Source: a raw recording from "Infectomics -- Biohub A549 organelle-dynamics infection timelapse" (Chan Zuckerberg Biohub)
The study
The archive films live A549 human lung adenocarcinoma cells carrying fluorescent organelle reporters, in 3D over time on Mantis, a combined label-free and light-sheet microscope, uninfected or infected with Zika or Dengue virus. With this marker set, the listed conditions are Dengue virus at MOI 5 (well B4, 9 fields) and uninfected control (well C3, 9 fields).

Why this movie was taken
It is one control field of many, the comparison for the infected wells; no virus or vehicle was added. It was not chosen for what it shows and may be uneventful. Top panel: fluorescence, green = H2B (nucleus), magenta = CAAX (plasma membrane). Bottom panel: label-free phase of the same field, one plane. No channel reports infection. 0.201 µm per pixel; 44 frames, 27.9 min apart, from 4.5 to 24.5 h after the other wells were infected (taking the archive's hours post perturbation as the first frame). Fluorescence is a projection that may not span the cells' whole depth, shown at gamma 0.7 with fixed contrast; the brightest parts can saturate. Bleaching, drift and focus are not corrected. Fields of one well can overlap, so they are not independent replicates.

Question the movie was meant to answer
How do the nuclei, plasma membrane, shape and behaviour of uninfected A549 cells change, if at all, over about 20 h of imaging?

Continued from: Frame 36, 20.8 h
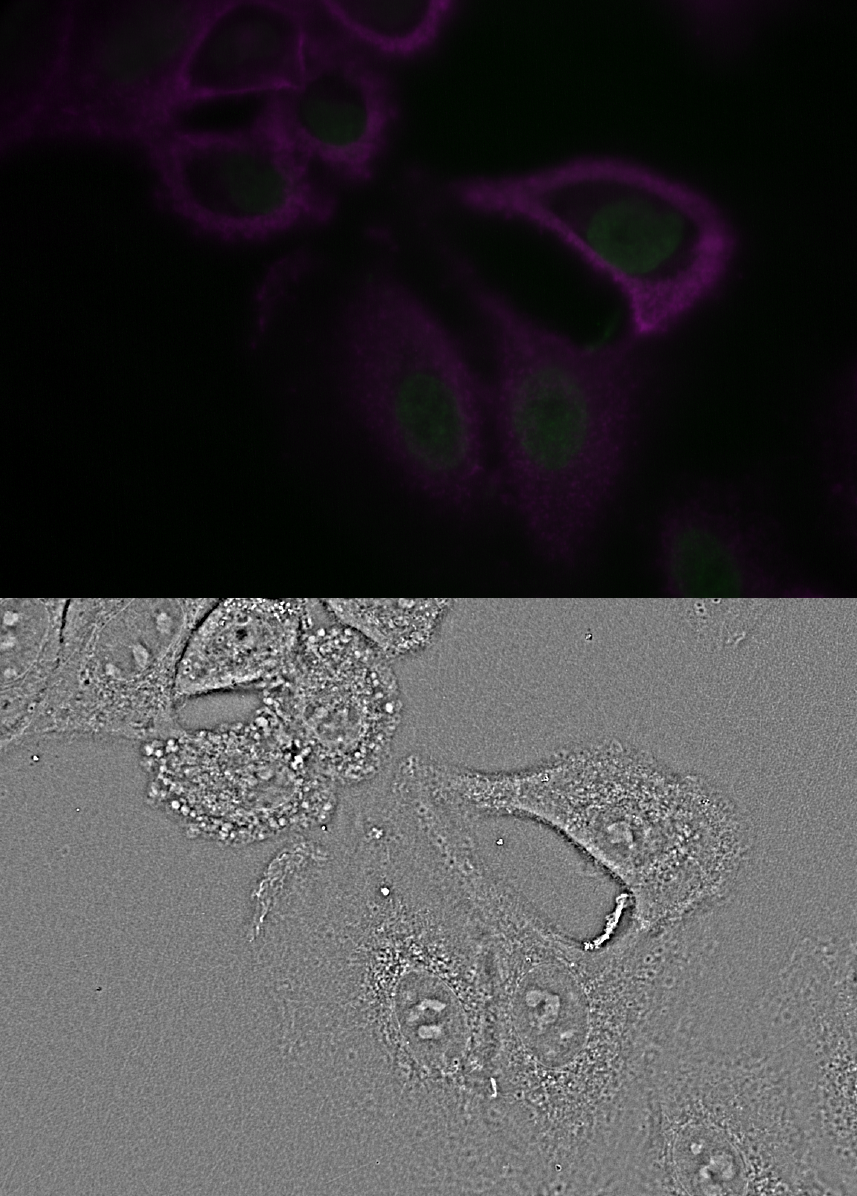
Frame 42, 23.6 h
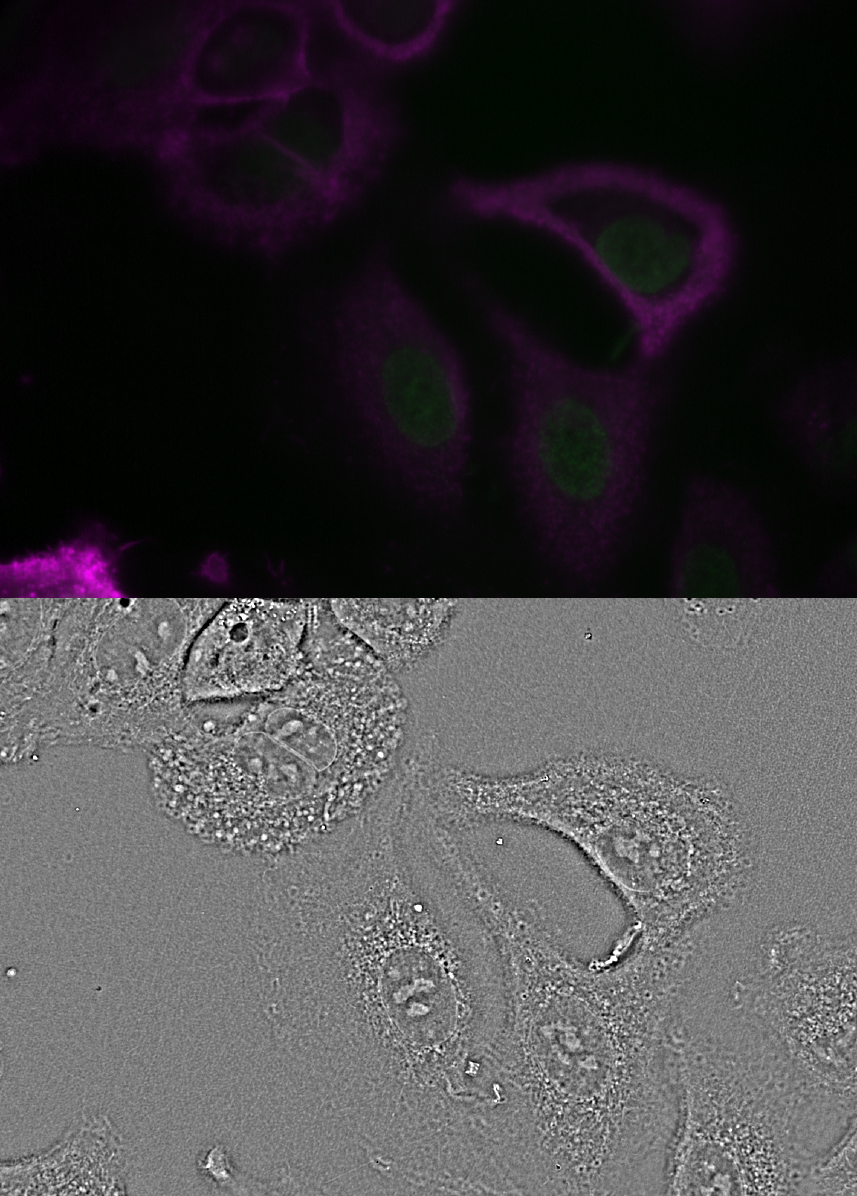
A second cell has divided, beyond the lower-corner cell. It was still spread at 22.2 h, with bright, mottled H2B as in early condensation. By 22.6 h it had rounded and pinched at the waist around two condensed chromatin masses, with retraction fibres where its margin had been, and by 23.1 h two daughters were flattening. Part of it lay outside the field, so the plate was not seen.

The island-edge cell's daughters have respread as a joined pair. By 21.7 h their margins had lost most of their beading, and CAAX marked a straight shared border, where two membranes probably lie side by side. Their nuclei stay pressed against it, larger and fainter in H2B, with clear nucleoli in phase, as expected when chromatin decondenses and ribosome production resumes. The opening beside their island neighbour has narrowed, so spreading partly refilled it.

The spread cells are separating again: their nuclei are roughly 9 µm farther apart, and thin lamella alone seems to bridge the gap. The lower nucleus moved about 8 µm without nearing the polarized cell, so I doubt sustained pull. The upper one has moved about 6 µm back toward the island, its outer ruffles gone by 23.1 h, so its earlier run was transient. A CAAX-bright, spiky cell has entered since 22.6 h, perhaps a high expresser or less bleached.

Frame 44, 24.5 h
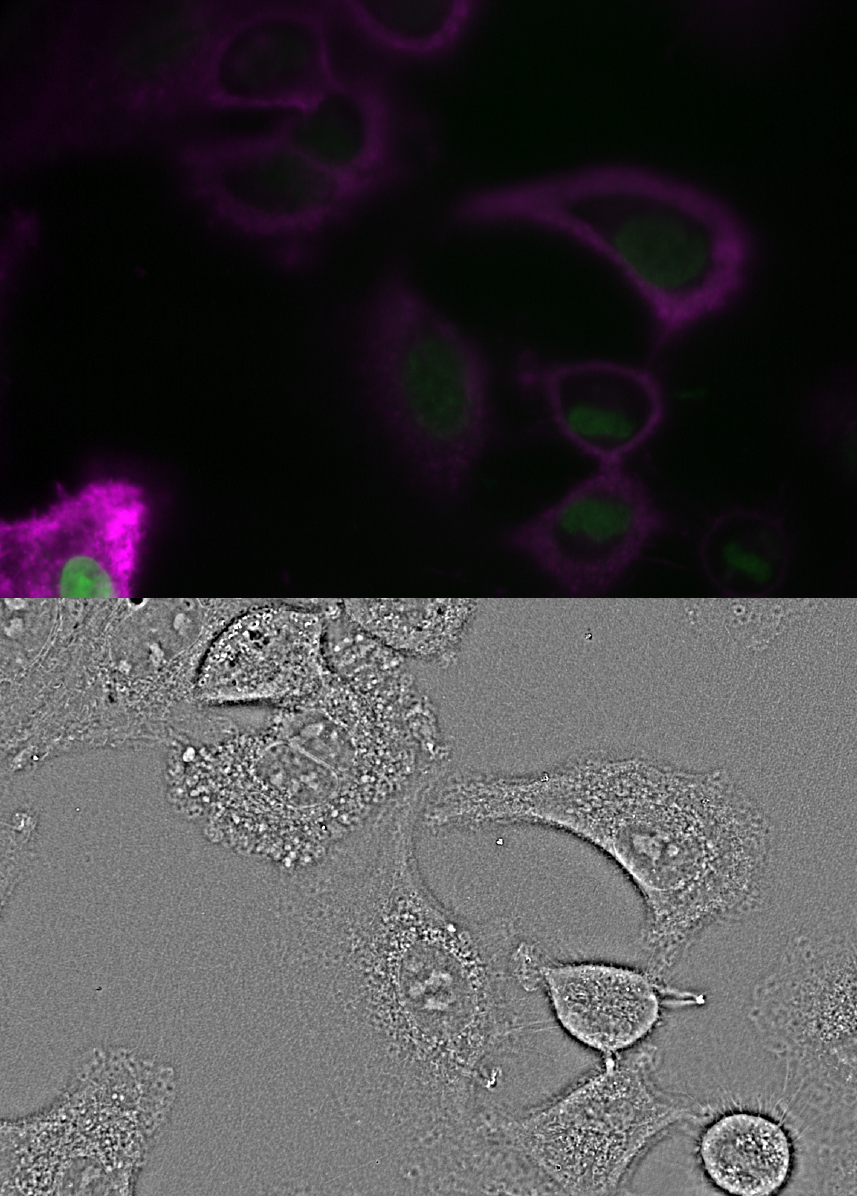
The lower spread cell has divided, and a neighbour has entered mitosis, so uninfected cells are still cycling at the end of imaging. At 23.6 h the first was flat with visible nucleoli. By 24.0 h it had rounded, left retraction fibres where its lamellae had been, and aligned its H2B into a metaphase plate. By 24.5 h two compact H2B masses lay about 19 µm apart, perpendicular to that plate, in daughters joined only by a narrow bridge, probably before abscission. One daughter is already flattening while the other remains dense in phase.

The neighbour's H2B was clumped at 24.0 h, as in prometaphase, and barred by 24.5 h, consistent with metaphase in a fully rounded cell.

The polarized cell keeps its concave edge although the dividing cell withdrew from its side, leaving only a thin CAAX strand between them, so its shape doesn't depend on the broad contact.

The bright entrant raised a ruffle, then spread. Its nucleus is about as bright in H2B as resident nuclei were at 4.5 h, which favours less bleaching. Its CAAX is brighter than theirs was even then, so high expression may add to this.

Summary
These A549 cells hold shape through a balance between actin-driven protrusion, adhesion and contraction, and some of them divide. From 4.5 to about 10 h, fronts were short-lived: the island-edge and polarized cells raised and lost CAAX-rich ruffles, often within one 28-minute interval, with little nuclear displacement. Competition for Rac and branched actin, or local Rac-then-Rho cycles (PMC10724141), could explain this; neither marker reports it. The polarized cell kept a concave edge throughout, probably under actomyosin tension. The two spread cells repeatedly separated and rejoined through thin lamellae, and the lower one met the polarized cell by 15.2 h. The upper one's persistent movement, about 11 µm by 18.0 h, had partly reversed by 23.6 h. Late in the film, cells divided. The island-edge cell rounded and reached metaphase by 18.9 h, had two daughters by 19.4 h, and these respread by 21.7 h. A cell at the field edge divided between 22.2 and 23.1 h. The lower spread cell was in metaphase at 24.0 h and had two chromatin masses by 24.5 h, when a neighbour was also in mitosis. No tracked cell clearly died.

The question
Partly answered. Uninfected cells kept their general organization: interphase nuclei stayed mostly smooth, with visible nucleoli, while shape and contacts changed continually and reversibly. The large nuclear changes were mitotic (18.9 to 19.4 h and 22.2 to 24.5 h). Ruffling is clear at 6.4 and 8.2 h, and remodelled contacts at 15.2 h. Rounding, dense phase and retraction fibres occurred in healthy division, so these alone shouldn't count as Dengue damage. In one Dengue field of the same set, several cells instead rounded from 13.3 h, stayed covered in blebs and did not respread by 24.5 h; persistence is the better sign, although other control fields also hold an occasional lasting round cell. Gradual changes in H2B or CAAX amount can't be judged, because bleaching and defocus dim both. One field with few cells gives no rates.

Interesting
All four recognized mitoses came after 18 h, three of them within about two hours near one corner. A well-wide delay from early light or handling stress is unlikely, because in another field of the same well cells were in mitosis at 5.0, 7.8 and 12.4 h. Local synchrony, perhaps between sister cells, or chance is left. Confidence is low with four events; trace lineages and count mitoses across wells with a cell-cycle reporter.

Large ruffles seemed rarer in the resident cells after about 13 h. Early stress, serum depletion or light exposure could contribute, but the bright entrant still ruffled at the end. Confidence is low, since dimming hides faint ruffles; score phase ruffles in every frame, in illuminated and unilluminated fields.

The polarized cell kept its concave edge for 20 h despite changing contacts, while its nuclear notch became shallower without disappearing for good. A contractile cable between adhesions is likely for the edge, though inward arcs can form without myosin IIA on patterned adhesion (PMC8391736). The notch could have reshaped, rotated or blurred. Confidence is moderate for the cable, low for nuclear reshaping. Image myosin and lamin in 3D, then cut the edge by laser or inhibit ROCK.

